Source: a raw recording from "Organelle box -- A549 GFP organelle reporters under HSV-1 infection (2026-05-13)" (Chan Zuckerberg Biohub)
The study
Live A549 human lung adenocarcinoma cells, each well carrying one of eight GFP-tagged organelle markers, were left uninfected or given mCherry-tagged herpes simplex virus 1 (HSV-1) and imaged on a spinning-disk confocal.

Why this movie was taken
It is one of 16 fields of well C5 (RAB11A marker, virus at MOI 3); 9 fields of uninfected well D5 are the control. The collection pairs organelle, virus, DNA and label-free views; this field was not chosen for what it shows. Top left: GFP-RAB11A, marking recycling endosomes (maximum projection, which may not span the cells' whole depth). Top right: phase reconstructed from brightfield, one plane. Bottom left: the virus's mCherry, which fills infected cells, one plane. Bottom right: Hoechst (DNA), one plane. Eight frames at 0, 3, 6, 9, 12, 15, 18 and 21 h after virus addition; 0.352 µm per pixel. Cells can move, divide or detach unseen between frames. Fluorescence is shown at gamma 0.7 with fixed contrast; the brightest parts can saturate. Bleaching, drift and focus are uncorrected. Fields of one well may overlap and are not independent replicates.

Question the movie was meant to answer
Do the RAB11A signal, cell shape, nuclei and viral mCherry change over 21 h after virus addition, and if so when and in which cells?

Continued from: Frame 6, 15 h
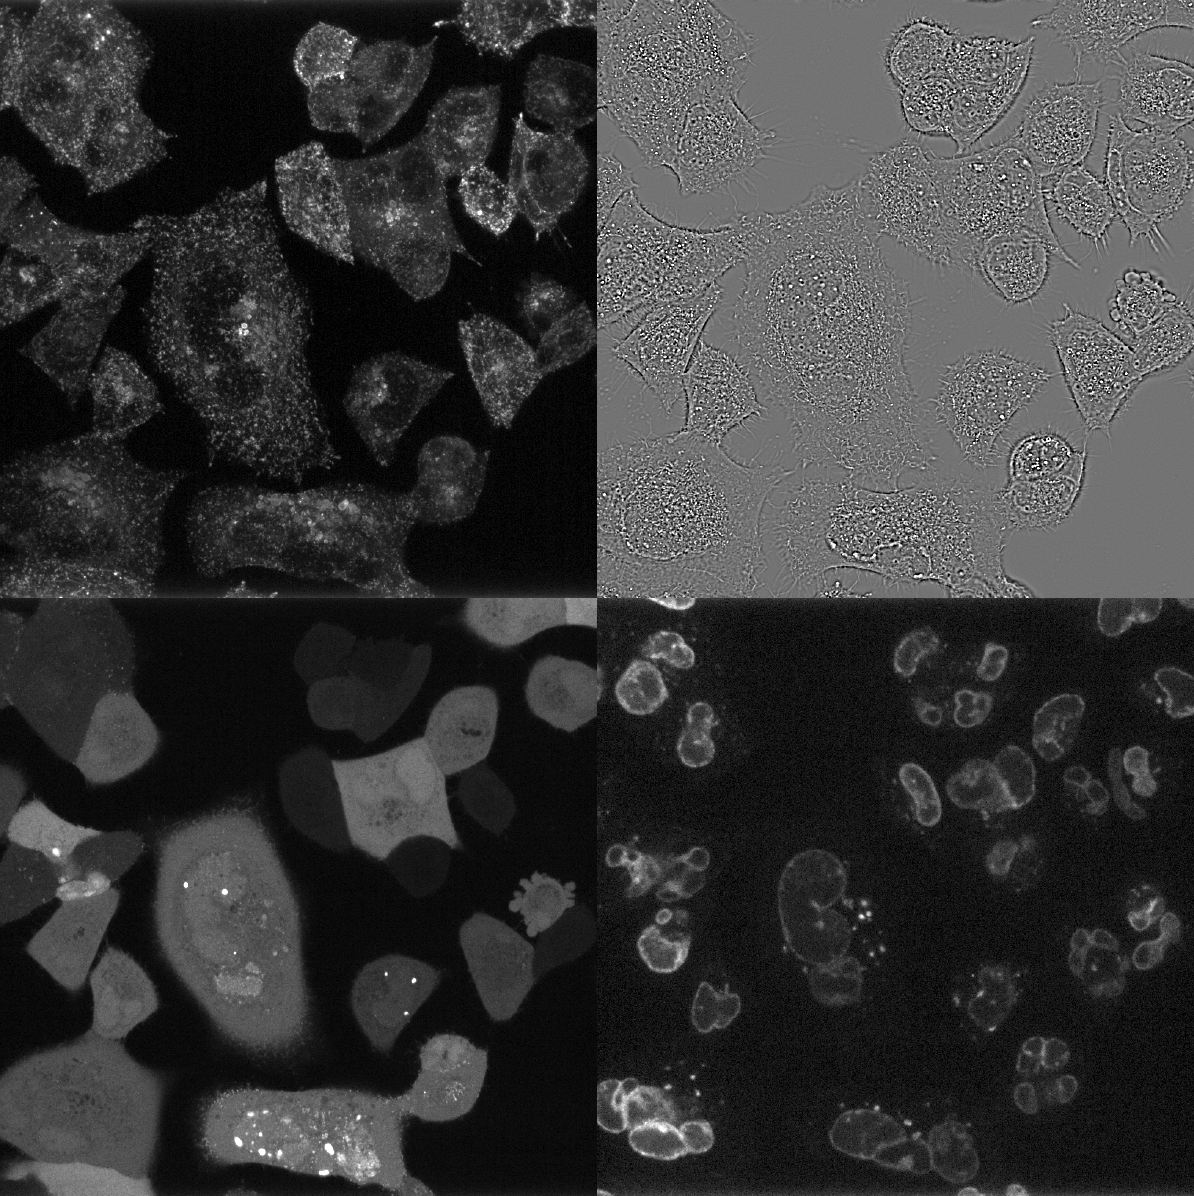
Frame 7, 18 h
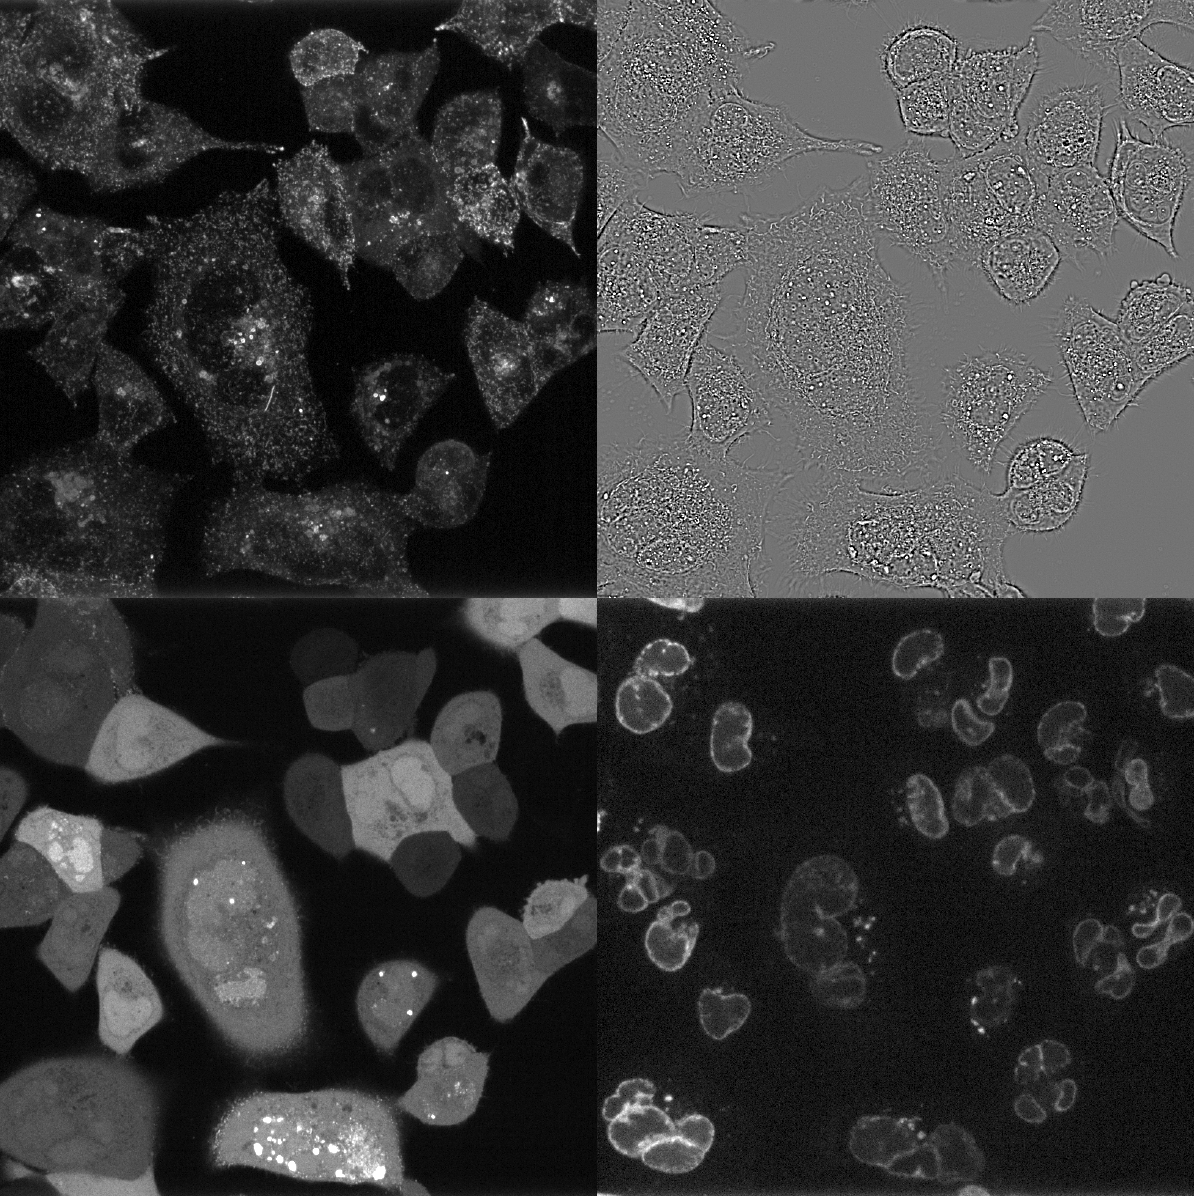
Viral protein is concentrating further in nuclei as well as filling cells, as expected if the late nuclear phase of infection is advancing. In the upper-central cell, whose nucleus stood only slightly above its cytoplasm at 12 h, the excess is now about a third; the tapering cell at upper left and the small cell left of the giant one show the same, while Hoechst remains mostly at their rims. The bright left-hand cell has built large mCherry bodies, probably enlarged replication compartments or protein aggregates. The giant cell's patch and the neighbouring cell's three foci persist.

Much dimmer cells still meet the upper-central cell at sharp boundaries, so contact and high expression do not ensure fusion. The lower-right pair still shares mCherry, but the signal drops across its neck to the multinucleate cell and that cell is drawing ahead in brightness, so any continuity there is weak or closed.

The right-edge cell has largely lost its blebs and settled against neighbours, so blebbing was not terminal. Large RAB11A bodies persist in the giant cell's cleft, now with a straight element about 9 µm long beside its second nucleus, possibly a recycling tubule, and similar bodies appear beside the neighbour's nucleus.

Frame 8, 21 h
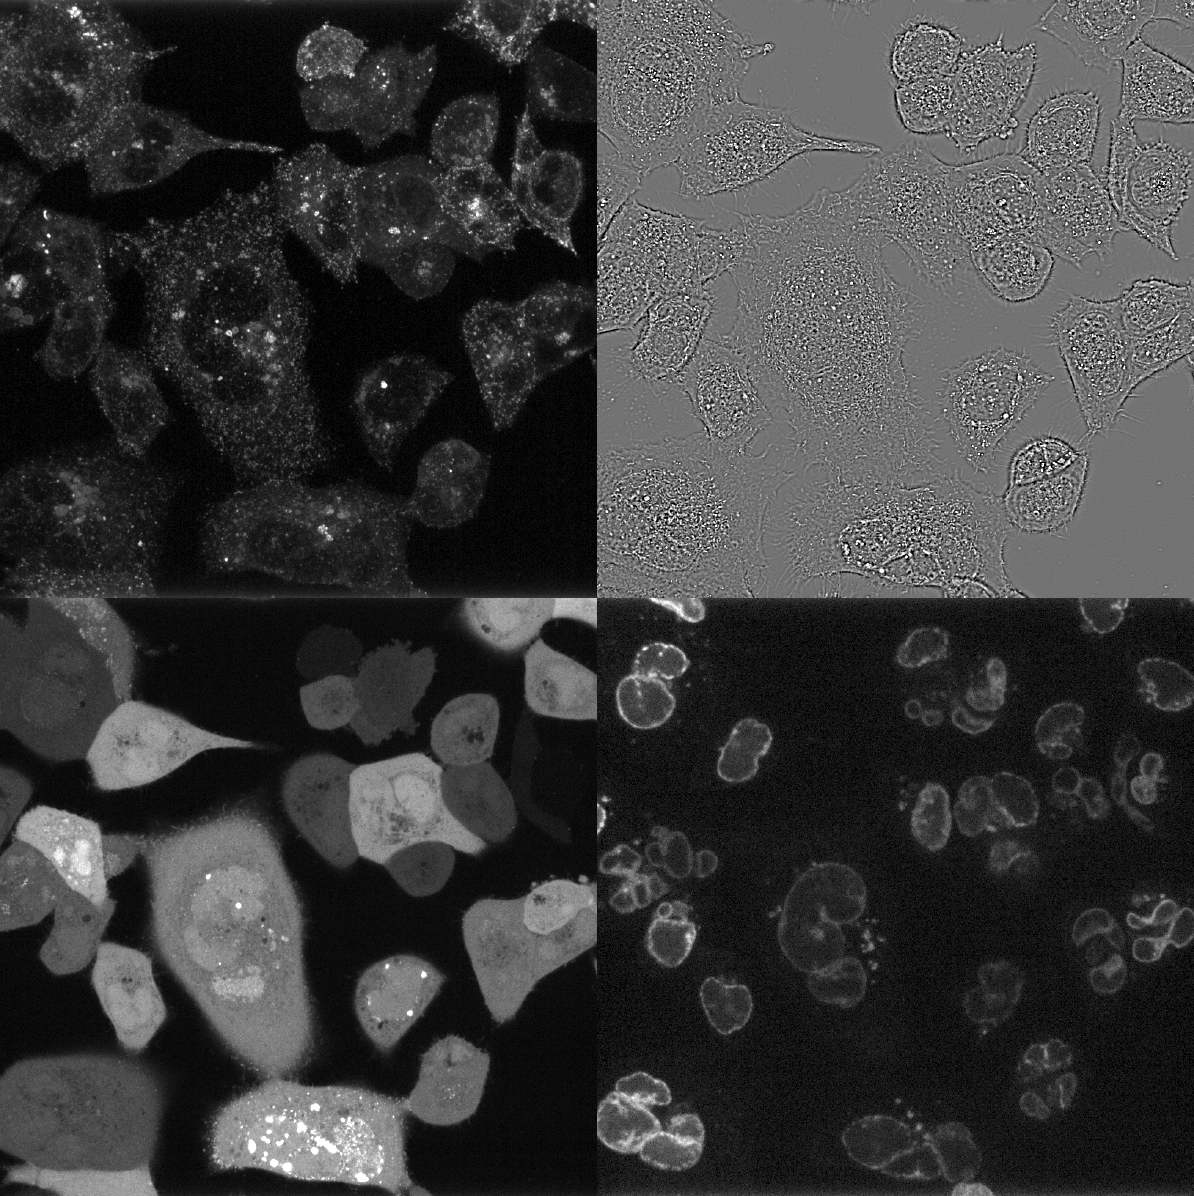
Cell fusion probably continues: in the right-hand group, two contacting cells that differed about 1.5-fold in mCherry at 18 h now share an even level with no visible boundary, as expected if their cytoplasm mixed. The giant cell's lower tip, separated from the multinucleate cell at 18 h, now meets it through a narrow mCherry-filled bridge, and the lower-right pair's neck to that cell is visible again. The pair stays much dimmer than the multinucleate cell, so touching processes are as likely there as open cytoplasm. The small bright cell on the right-hand group stays distinct, and the upper-central cell keeps sharp borders with its dimmer neighbours, so fusion is selective.

Infection is still recruiting late cells: a slender cell near the right edge now shows faint mCherry. The multinucleate cell retains abundant bright bodies, and Hoechst remains rim-enriched in many nuclei. A dim cell at the top has drawn back to a spiky edge, but most cells stay attached, so viral expression far outpaces cell loss here.

RAB11A remains heterogeneous. The cell right of the upper-central one has swapped dense scattered puncta for a compact bright cluster, possibly pericentrosomal gathering. The giant cell keeps its large bodies, but its straight element is gone, so that possible tubule was transient or moved.

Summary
RAB11A endosomes recycle membrane in these A549 cells, while HSV-1 replicates in nuclei and probably takes its envelope from endocytic membrane whose supply needs RAB5 and RAB11 (PMC8262985). At 0 h the cells formed a spread sheet with dispersed RAB11A puncta and largely solid nuclei. Gaps and small blebs appeared at 3 h, and by 6 h most cells had contracted, leaving retraction fibres, when only three cells showed clear mCherry. Viral expression reached roughly a dozen cells by 9 h and most by 15 h, with late cells still appearing at 21 h. Several cells respread meanwhile, but the sheet never regained its starting cover. From 9 h Hoechst increasingly outlined nuclear rims, consistent with replication compartments displacing host chromatin. mCherry foci lay over some nuclei from 9 h, and nuclear enrichment strengthened to 18 h. Some neighbours probably fused, as HSV-1 glycoproteins can cause, although wild-type HSV-1 rarely does so (PMC5962101); others kept sharp borders. Large RAB11A bodies gathered beside some nuclei from 12 h. Most cells remained attached.

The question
Yes, all four change, in this order. Cell shape goes first: cover falls from about 84% of the field at 3 h to 57-72% at 9 h, depending on the channel, mostly in cells without clear mCherry, then recovers only slightly. Two other fields of the infected well also contract, whereas three uninfected fields spread to near confluence. Viral mCherry is absent at 0 and 3 h, clear in three cells at 6 h, then spreads and brightens unevenly. Nuclei with Hoechst brighter at the rim than inside go from none at 0 h to about a fifth at 9 h and half at 18 h (a third at 21 h), against 5-18% in uninfected fields from 9 h. RAB11A changes in a subset: large perinuclear bodies build from 12 h in the multinucleate and giant cells, while the upper-central cluster shrinks. Large bodies also multiply in the other infected fields, but not in uninfected ones. Overall RAB11A signal halves here but falls by about a quarter in uninfected fields, so bleaching explains only part. One well of each kind ties these changes to the infected well, but cannot separate virus entry, viral expression and inoculum effects.

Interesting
1. Contraction preceded detectable mCherry and partly reversed as expression rose. Its absence from well D5 makes a general imaging stress unlikely; an early response to virus entry or immediate-early expression, or to the inoculum, remains open. Add mock inoculum and UV-inactivated virus, and image every few minutes from 0 to 6 h.

2. In the giant cell, the second nucleus holds a textured mCherry patch from 12 to 21 h while bright foci lie over the folded one; both carried only small foci at 9 h. Nuclei in apparently shared cytoplasm may be at different replication stages. Confidence is moderate for the difference and low for its meaning. Test with z-stacks, ICP8 and capsid staining, and viral-genome FISH.

3. Extranuclear Hoechst specks near the giant nucleus's cleft become prominent by 12-15 h and coincide with mCherry specks from 15 h in the same kind of single-plane image. They also lie close to the large RAB11A bodies, though that view is a projection. Faint mCherry-channel specks lie among Hoechst specks in another cell at 0 and 3 h, before viral expression, which favours autofluorescent or dye-filled lysosomes over cytoplasmic viral DNA, without excluding it. Test with LAMP1 and TFAM staining, unlabelled virus, viral-genome FISH and electron microscopy.

